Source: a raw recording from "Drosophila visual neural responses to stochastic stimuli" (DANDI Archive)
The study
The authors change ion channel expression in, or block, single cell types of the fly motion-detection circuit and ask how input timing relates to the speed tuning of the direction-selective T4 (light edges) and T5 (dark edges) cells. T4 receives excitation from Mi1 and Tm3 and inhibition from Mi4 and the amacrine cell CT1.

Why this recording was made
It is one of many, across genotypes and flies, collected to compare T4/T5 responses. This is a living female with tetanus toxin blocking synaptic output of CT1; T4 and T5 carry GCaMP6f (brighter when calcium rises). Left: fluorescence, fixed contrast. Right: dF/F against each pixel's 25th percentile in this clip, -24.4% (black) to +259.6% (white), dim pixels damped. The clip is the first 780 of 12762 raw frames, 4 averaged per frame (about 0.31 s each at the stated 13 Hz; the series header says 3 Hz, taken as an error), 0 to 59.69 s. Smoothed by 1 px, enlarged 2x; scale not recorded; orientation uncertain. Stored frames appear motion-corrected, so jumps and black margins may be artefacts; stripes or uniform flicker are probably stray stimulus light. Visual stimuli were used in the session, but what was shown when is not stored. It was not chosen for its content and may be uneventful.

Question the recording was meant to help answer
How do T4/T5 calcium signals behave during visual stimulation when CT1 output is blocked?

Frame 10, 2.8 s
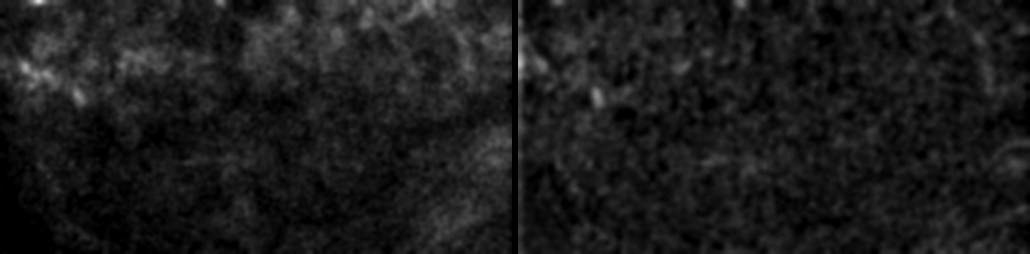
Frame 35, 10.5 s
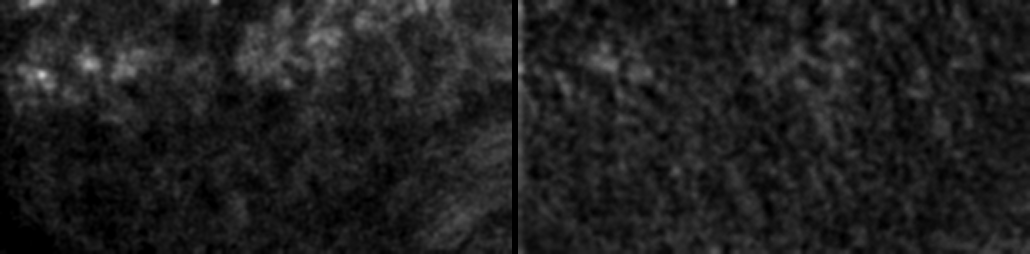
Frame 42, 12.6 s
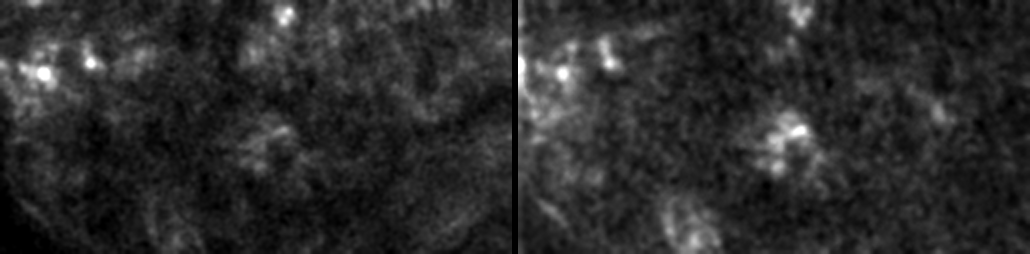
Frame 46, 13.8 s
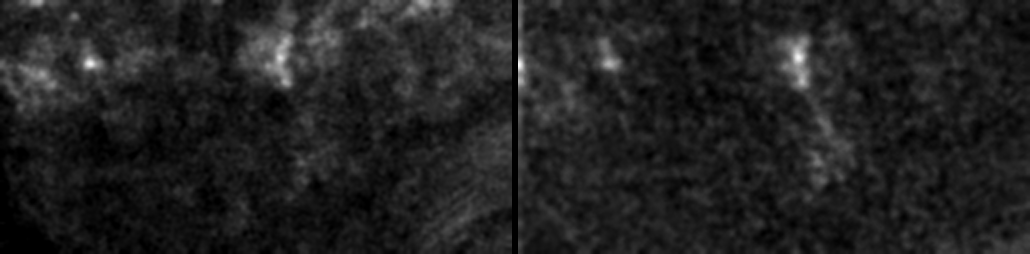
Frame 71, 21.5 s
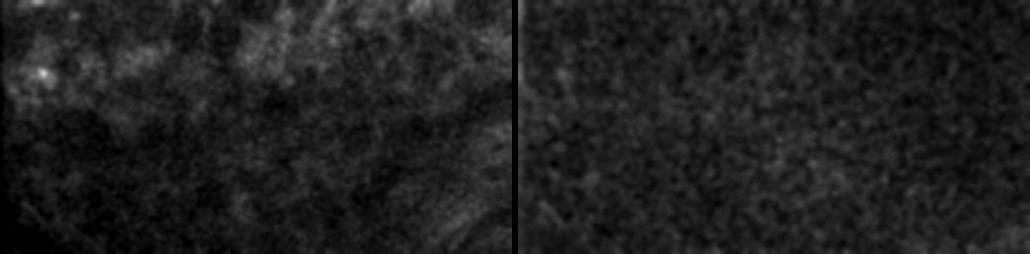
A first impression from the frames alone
Band process and deep tuft light up with a connecting fibre, as if one cell were seen end to end. At 13.5 and 13.8 s a bright band process, a thin oblique fibre and a fainter deep tuft are raised together in steady tissue. This is the clearest candidate in the clip for a single T4/T5 cell, or a small bundle, caught with two arbors and the connecting neurite in one plane. It also climbs steadily for about a second, unlike the sub-second bursts elsewhere. T4/T5 cells are known to have a dendrite and an axon terminal joined by a thin neurite. That this fibre is that link is inferred.

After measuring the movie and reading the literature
A nerve fibre lights up beneath its arbor
Once in a minute of recording, a branch of nerve-cell tissue in a fly's motion-vision centre and the thin fibre below it glowed together for about one and a half seconds, while a deeper tuft that looked attached faded sooner and may belong to another cell.

Whether this is one cell cannot be settled: no z-stack or full-rate data were available, and the repeat test failed. T4 and T5 cells carry motion signals from a dendrite in the medulla or lobula to a terminal in the lobula plate. The first reader thought one such cell was caught whole, with band process, oblique fibre and deep tuft glowing together.

The glow is real. All three brighten in frames 43-48. The fibre's contrast is 7.3; none of 5,000 random lines exceeds 1.8. Shift is at most 0.6 px and the band is unsaturated. The frame brightens overall at 42-44, but the fibre is clearest at 46-47, when that has passed. The slow climb is uncommon, not unique (about 15% of events).

In this one event band and fibre behave as one. The fibre leaves the band's tip, their traces correlate at 0.92, and 0 of 432 boxes elsewhere match that. I put one neurite or tight bundle at about 70%. Against it, the band fired again at frame 93 without the fibre (1 of 2 band peaks joint), and correlation outside the event is only 0.17. Many cells share the band, so this is not a refutation.

The tuft fits worse. Only 1 of its 3 strong peaks is joint; at frames 130 and 135 it fires without the others. It keeps 20-34% of its signal from frame 46 to 48, while the band keeps 68-70% and the fibre 82-97%. A neighbouring arbor fires beside it at frames 42-43. The tuft may be another cell with the same view (about 50%) or the same cell's faster-fading arbor (about 40%). In favour of the latter, a lit path does run from fibre to tuft, though only just above background in places.

Averaging four raw frames and smoothing blur timing below 0.3 s and can merge neighbouring fibres; a single optical plane can overlay different cells. These could make separate cells look joined, but could not create the line. The 8-bit, gamma-coded excerpt limits fine ratios, and one minute of a much longer recording limits the count to one.

Two of five other movies, the Mi1 control and Tm3-Slo, have a fibre lighting with an arbor, one measured event each, with little correlation otherwise. Nothing ties this to CT1 block. The nearest paper opened, PMC5582866, gives the same cells and method. The source paper could not be opened. What remains is an illustration of known anatomy, and a candidate for tracing.

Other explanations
(a) The tuft belongs to another T4/T5 cell, or to the hood arbor of frames 42-43, coactive because the neuropils are retinotopic (about 50%). For: 2 of 3 tuft peaks occur without band or fibre; a leg of the hood runs into the tuft at frames 42-43; the band's correlation is broad over deep tissue (0.35-0.50 at x 280-345, frame mean removed, event excluded). Against: fibre, side branch and tuft look continuous at frames 45-47; the weakest point from fibre end to tuft is 10.8 against background SD 3.2; tuft correlation with both is above chance outside the event (0.24 and 0.23, circular-shift p < 0.001), although shared retinotopy would also give this.

(b) One cell with different calcium kinetics in its two arbors (about 40%). For: half-fall order tuft (45.8-46.5), side branch (47.0), fibre (48.4-48.5), band (48.8-48.9). The fitted hood-arbor weight is zero at frames 46-48. Against: n = 1; the size of the difference changes with pixel choice; rise order is contaminated by the hood arbor and the frame-42-44 brightening.

(c) A bundle of neurites, or band and fibre of different cells overlapping in projection: not excluded. The fibre is about 10 displayed px wide and no scale is stored.

(d) Motion, saturation or noise as the whole cause: excluded for the fibre's presence. Slight focus change is not independently measurable.

(e) An effect of CT1 block: unsupported. A similar event occurs in the Mi1 control, and rates between genotypes were not compared.

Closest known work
Nearest opened: PMC5582866 (Haag et al. 2017). Same: T4/T5 with dendrites in medulla or lobula projecting to lobula-plate layers, imaged by two-photon calcium. Differs: recordings in the lobula plate; the passages read describe no fibre lighting with an arbor. What is left as new here is only an unproven example, plus an unresolved difference in fading.

PMC7069908 (opened; review): direction selectivity on T4/T5 dendrites, terminals in four layers. Same anatomy; no comparable event in passages read. It cites Yang et al. 2016, subcellular voltage and calcium imaging, which was not opened.

PMC12724164 (opened): EM dendrite morphology and axonal projections. Anatomy only.

PMC5047565 (abstract only): T4/T5 terminal calcium in the lobula plate.

PMC6797552 (abstract only): axon paths through the second optic chiasm.

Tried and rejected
Seeded correlation maps did not isolate one component: they give a broad vertical zone. Raw band-fibre region correlation outside the event (0.65-0.75) was mostly neighbourhood signal and fell to 0.17 after local background removal. Rise order as propagation was rejected (hood arbor, frame-42-44 brightening). The line detector favoured bright blobs, so its hits were checked by eye. Peak counting and a box null were run on review: they support joint timing in the event and count against a repeat. More frames of the other CT1-TNT movies were inspected, without a clear joined case. Later parts of the recording (12,762 raw frames) are not available here.

